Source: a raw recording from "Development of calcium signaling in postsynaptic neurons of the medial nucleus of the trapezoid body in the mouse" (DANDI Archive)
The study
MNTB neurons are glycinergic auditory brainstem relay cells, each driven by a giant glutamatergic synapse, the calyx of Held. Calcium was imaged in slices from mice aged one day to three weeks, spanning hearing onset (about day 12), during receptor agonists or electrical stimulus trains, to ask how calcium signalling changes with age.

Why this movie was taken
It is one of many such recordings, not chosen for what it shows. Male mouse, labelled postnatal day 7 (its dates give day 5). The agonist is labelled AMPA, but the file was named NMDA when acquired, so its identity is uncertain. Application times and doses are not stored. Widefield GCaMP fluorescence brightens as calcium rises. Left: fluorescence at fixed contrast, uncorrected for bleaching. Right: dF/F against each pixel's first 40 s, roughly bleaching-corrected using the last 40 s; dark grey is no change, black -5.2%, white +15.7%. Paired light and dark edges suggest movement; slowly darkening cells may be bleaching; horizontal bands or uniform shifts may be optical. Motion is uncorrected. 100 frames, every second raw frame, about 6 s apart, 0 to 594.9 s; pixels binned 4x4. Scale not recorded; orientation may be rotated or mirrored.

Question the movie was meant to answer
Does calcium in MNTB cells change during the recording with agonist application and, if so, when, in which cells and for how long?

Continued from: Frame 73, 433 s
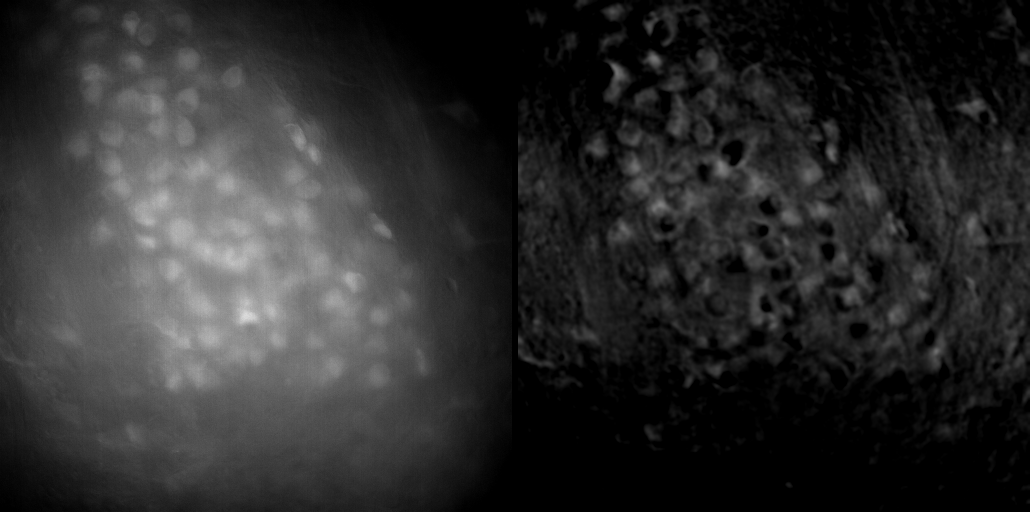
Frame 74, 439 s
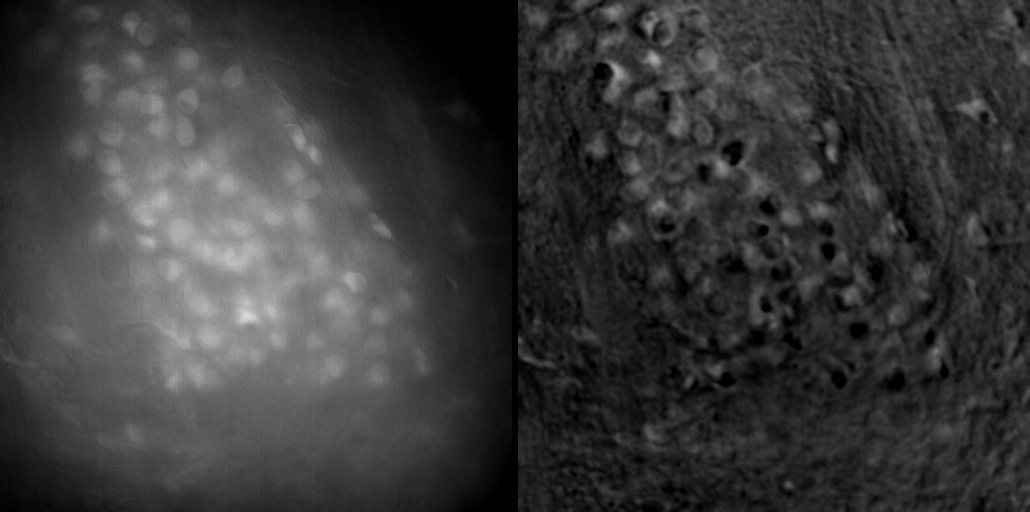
The sudden dimming reverses within one step, between 433 and 439 s, and fibre tissue and cell-poor tissue at both ends of the field recover along with the somata. This confirms the optical reading, because calcium entry would not restore cells and empty tissue together.

With the dimming gone, most principal neurons keep the pattern they had before it. Paler somata remain toward the sparse end and along the streaked flank, while many deeper ones stay dark, including several at the cluster's far end that the dimming had hidden. The exception is a soma in the sparse half of the cluster, which is clearly paler than at 427 s, with no matching dark edge; another on the flank side has also gained contrast. Calcium is therefore probably still climbing in single principal cells on top of a mosaic that mixes earlier rises with slow displacement, focus change and bleaching. Outside the nucleus, the upper neuron is unchanged, pale with its dark edge.

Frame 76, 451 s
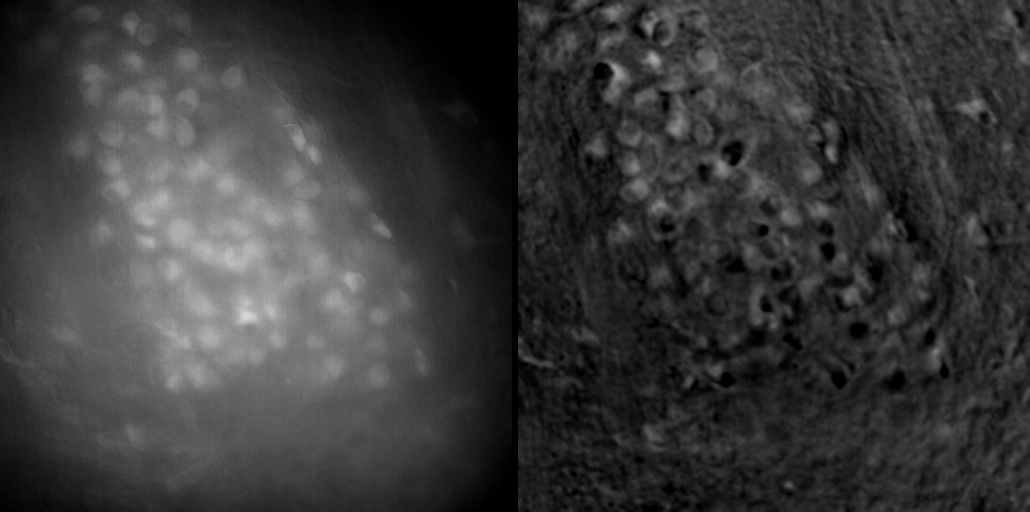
More MNTB principal neurons raise their calcium, each on its own rather than as a shared response. A soma in the middle of the cluster, dark at 439 s, lightens across its body within one 6 s step and stays lighter at 451 s, while the dark soma beside it is unchanged. Over the same seconds a soma on the side away from the streaked flank becomes paler as a whole cell, and one in the sparse half reaches its plateau. Slice drift or an optical flicker should alter neighbours too, so these changes are cell-specific, and the central cell's onset is steeper than the climbs over tens of seconds seen before.

A burst of spikes opening voltage-gated calcium channels could do this, either spontaneously or through residual agonist. A very local focus change is not excluded. Because the central soma was below its early baseline, its lightening shows a relative increase, not calcium above the starting level.

Outside the nucleus, the upper neuron is unchanged.

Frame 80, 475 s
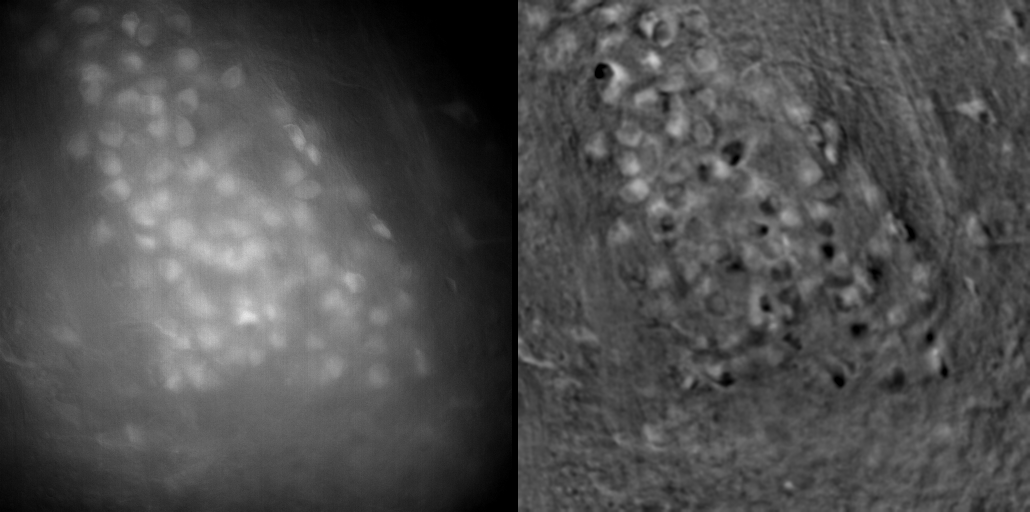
Single MNTB neurons keep their own time courses between 451 and 475 s. The central soma that lightened at 445 s stays raised until about 463 s and is dark again by 475 s even though the tissue around it is paler. An elevation of roughly 25 s with a steep start and a quick end suggests calcium entry followed by clearance, with local refocusing less likely. The soma on the side away from the flank instead keeps climbing and is brightest at 475 s, while the one in the sparse half holds its plateau.

No response is shared. Tissue at both ends of the field darkens at 457 s and recovers within one step, and by 475 s the whole field has lightened, cells and cell-poor tissue together, so this is optical rather than calcium leaving and re-entering cells. The elongated profile in the streaked flank gains a sharper dark edge at 463 s and keeps it, which shows that local movement continues and limits confidence in the slower rises.

Outside the nucleus, the upper neuron stays pale with its dark edge, and no renewed response follows.

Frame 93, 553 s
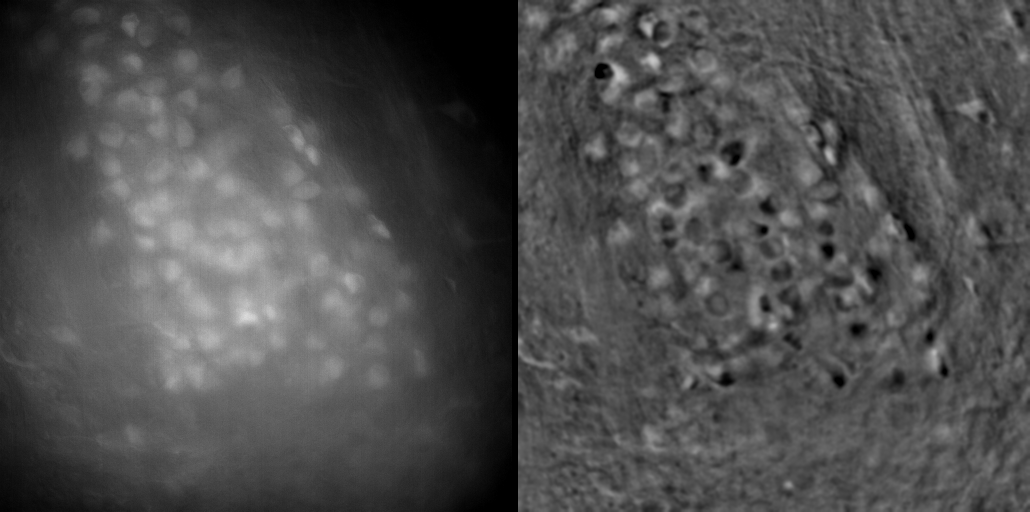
The late MNTB calcium rises now subside, and no new one begins. The clearest fading is in the somata that were palest at 475 s, on the side away from the streaked flank and in the sparse half, which lose contrast steadily to 553 s. Slow calcium clearance would do this, although ring-like outlines in some central somata point to continuing focus change, and bleaching may add to the decline.

The soma near the cluster's far end, close to the flank, behaves differently. It flashes for a single frame at 487 s and again at 529 to 535 s, recovering fully each time, while the cells beside it hold steady and the slice barely moves. Together with its earlier flashes at 168, 246 to 252 and 318 to 325 s, this is a recurrent calcium transient, best explained by bursts of spontaneous or locally driven firing that open voltage-gated channels. Because samples are 6 s apart, more events may have been missed. It also shows that spontaneous activity can raise calcium in one principal neuron without agonist reaching it anew.

Outside the nucleus, the upper neuron keeps its paleness and dark edge about 410 s after onset. Such fixed paired contrast now favours displacement over residual calcium.

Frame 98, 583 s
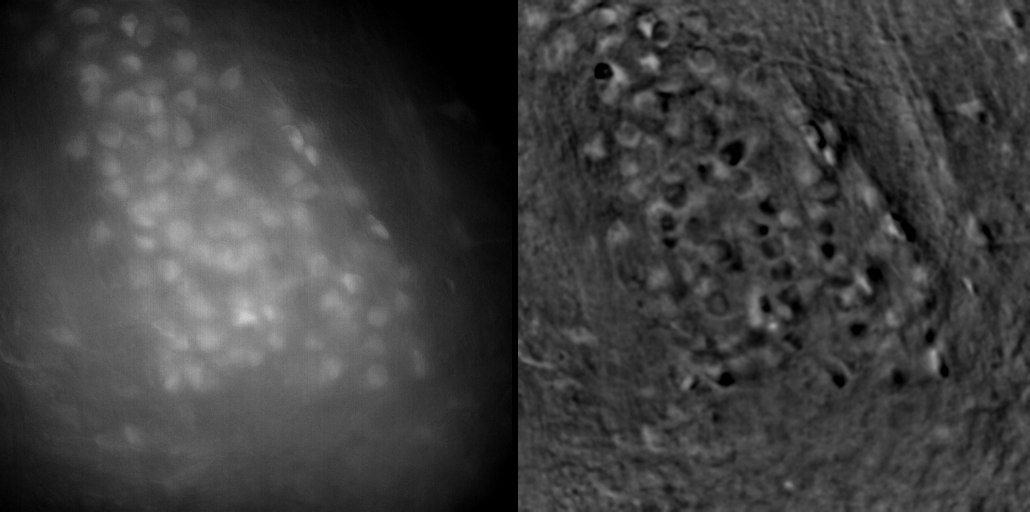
The MNTB neurons show no new calcium response in this stretch: from about 565 s, somata, neuropil and cell-poor tissue darken together, most deeply in the fibre tissue beside the streaked flank. Calcium clearance would pick out active cells, so an optical change or leftover bleaching is likelier. The slice also shifts more abruptly between about 565 and 577 s, which sharpens edges and changes the apparent brightness of many somata at once, in both directions. Several somata that had stayed pale since their late rises fade in the same steps, so that loss cannot be read as calcium recovery. Outside the nucleus, the upper neuron dims along with its surroundings.

The shared calcium rise of this movie so far remains the one that began at 144 s, strong beyond the flank and brief in a minority of principal somata. The later rises came one cell at a time. Cells that never brightened may have received little agonist, or their calcium entry may be too small to show through the glow and movement; they do not thereby lack functional AMPA or NMDA receptors. Because the bleaching correction draws on these last seconds, it could also hide a small, lasting elevation shared by the whole nucleus.

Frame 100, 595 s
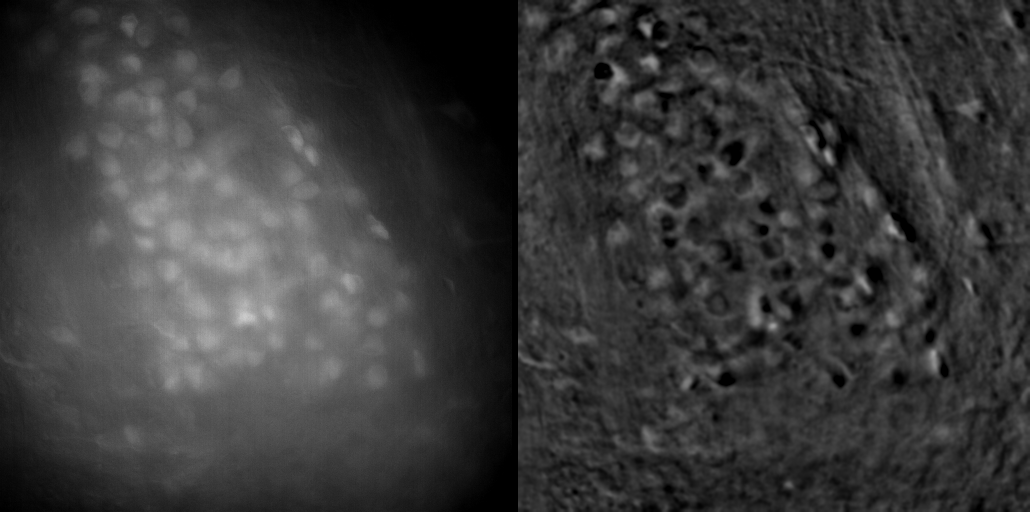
The MNTB neurons finish the recording without a shared calcium response: between 583 and 595 s, most pale, dark-centred and ring-like somata keep their contrast. The far-end soma that flashed repeatedly looks brighter again from 589 s, possibly another burst, though the slice is still moving. The slight dimming includes cell-poor tissue, so it is probably optical or leftover bleaching. The upper neuron outside the nucleus keeps its paleness and dark edge, which favours lasting displacement over calcium still being handled 450 s after onset.

Overall, calcium behaves in three ways. A shared rise begins at 144 s in at least three neurons and the neuropil beyond the flank, joined within 12 s by a scattered minority of principal somata; the MNTB cells recover within about 20 to 30 s, the outside cells more slowly. Then, from about 325 to 475 s, around ten principal somata rise one by one and mostly recover over a minute or more. One further soma produces brief, recurrent transients. Agonist is a plausible trigger for the first, since so many cells start together, but the missing application time leaves synaptic firing open. The late rises could be delayed drug action, spontaneous activity or failing calcium control, and drift adds doubt to the slowest.

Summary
MNTB principal neurons normally fire when calyceal glutamate opens their AMPA and NMDA receptors; bath agonist bypasses the calyx, and calcium enters through voltage-gated channels and permeable receptors until pumps, exchangers and stores clear it. Here the principal neurons began quiet, while the slice crept steadily from the start, giving their somata paired edges.

At 144 s, at least three neurons beyond the streaked flank abruptly raised calcium in somata and processes, and the surrounding glow, probably partly neuropil, grew with them. Between 144 and 156 s, at least seven scattered MNTB somata also brightened as whole cells, then recovered within about 20 to 30 s. The outside cells declined over the next minute or more. The upper neuron's later paleness, eventually paired with a dark edge, increasingly looks like displacement.

From about 325 to 475 s, around ten principal somata rose one after another, most climbing over 10 to 40 s and fading more slowly. One far-end soma produced brief transients at 168, 246 to 252, 318 to 325, 487 and 529 to 535 s. Band dimming near 433 and 457 s was optical.

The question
Yes, calcium changes, but unevenly. It rises strongly beyond the nucleus at 144 s, peaks within about 12 s and stays clear for 30 to 60 s; its end is blurred by dimming and movement. In the MNTB a minority of somata join at 144 to 156 s, briefly and weakly (about 1% above their surroundings), and most show nothing detectable. Later rises, such as those at 349, 367, 415 and 475 s, are confined to single cells; focus may contribute to the slowest. In five other recordings of the series, calcium also first rises broadly between about 144 and 200 s, which supports agonist arrival at 144 s, but without application times or certain agonist identity this stays an inference. A weak or lasting rise across the nucleus could be hidden.

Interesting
1. Neurons beyond the flank responded more strongly and for longer than MNTB cells. They may belong to a neighbouring group such as the ventral nucleus of the trapezoid body, whose glycinergic cells lie ventrolateral to the MNTB and project into it (PMC4114201), but their identity is unknown. In another recording from the same mouse, tissue outside also led, and most MNTB somata followed 20 to 40 s later, so the weak MNTB response here is not a general property of this age. Dose, agonist or access could differ. Timed local puffs, receptor blockers and post hoc staining would test this.

2. Principal somata rose singly minutes after the shared response. I am fairly confident that the sharpest are calcium, because they brighten as whole cells while neighbours stay flat. Slow drug penetration, recurrent firing or delayed loss of calcium control could explain them; glutamate-driven delayed calcium deregulation is known in cultured cortical neurons (PMC9313431), though most of these cells partly recovered. Washout controls, tetrodotoxin and a viability dye would separate these.

3. One soma flashed at least five times, starting with an event separate from the shared peak. This suggests bursts of firing that persist without cochlear drive, intrinsic or from surviving synapses. Faster imaging with and without glutamate blockers would show which. The glow around the outside cells could similarly be partly network firing.

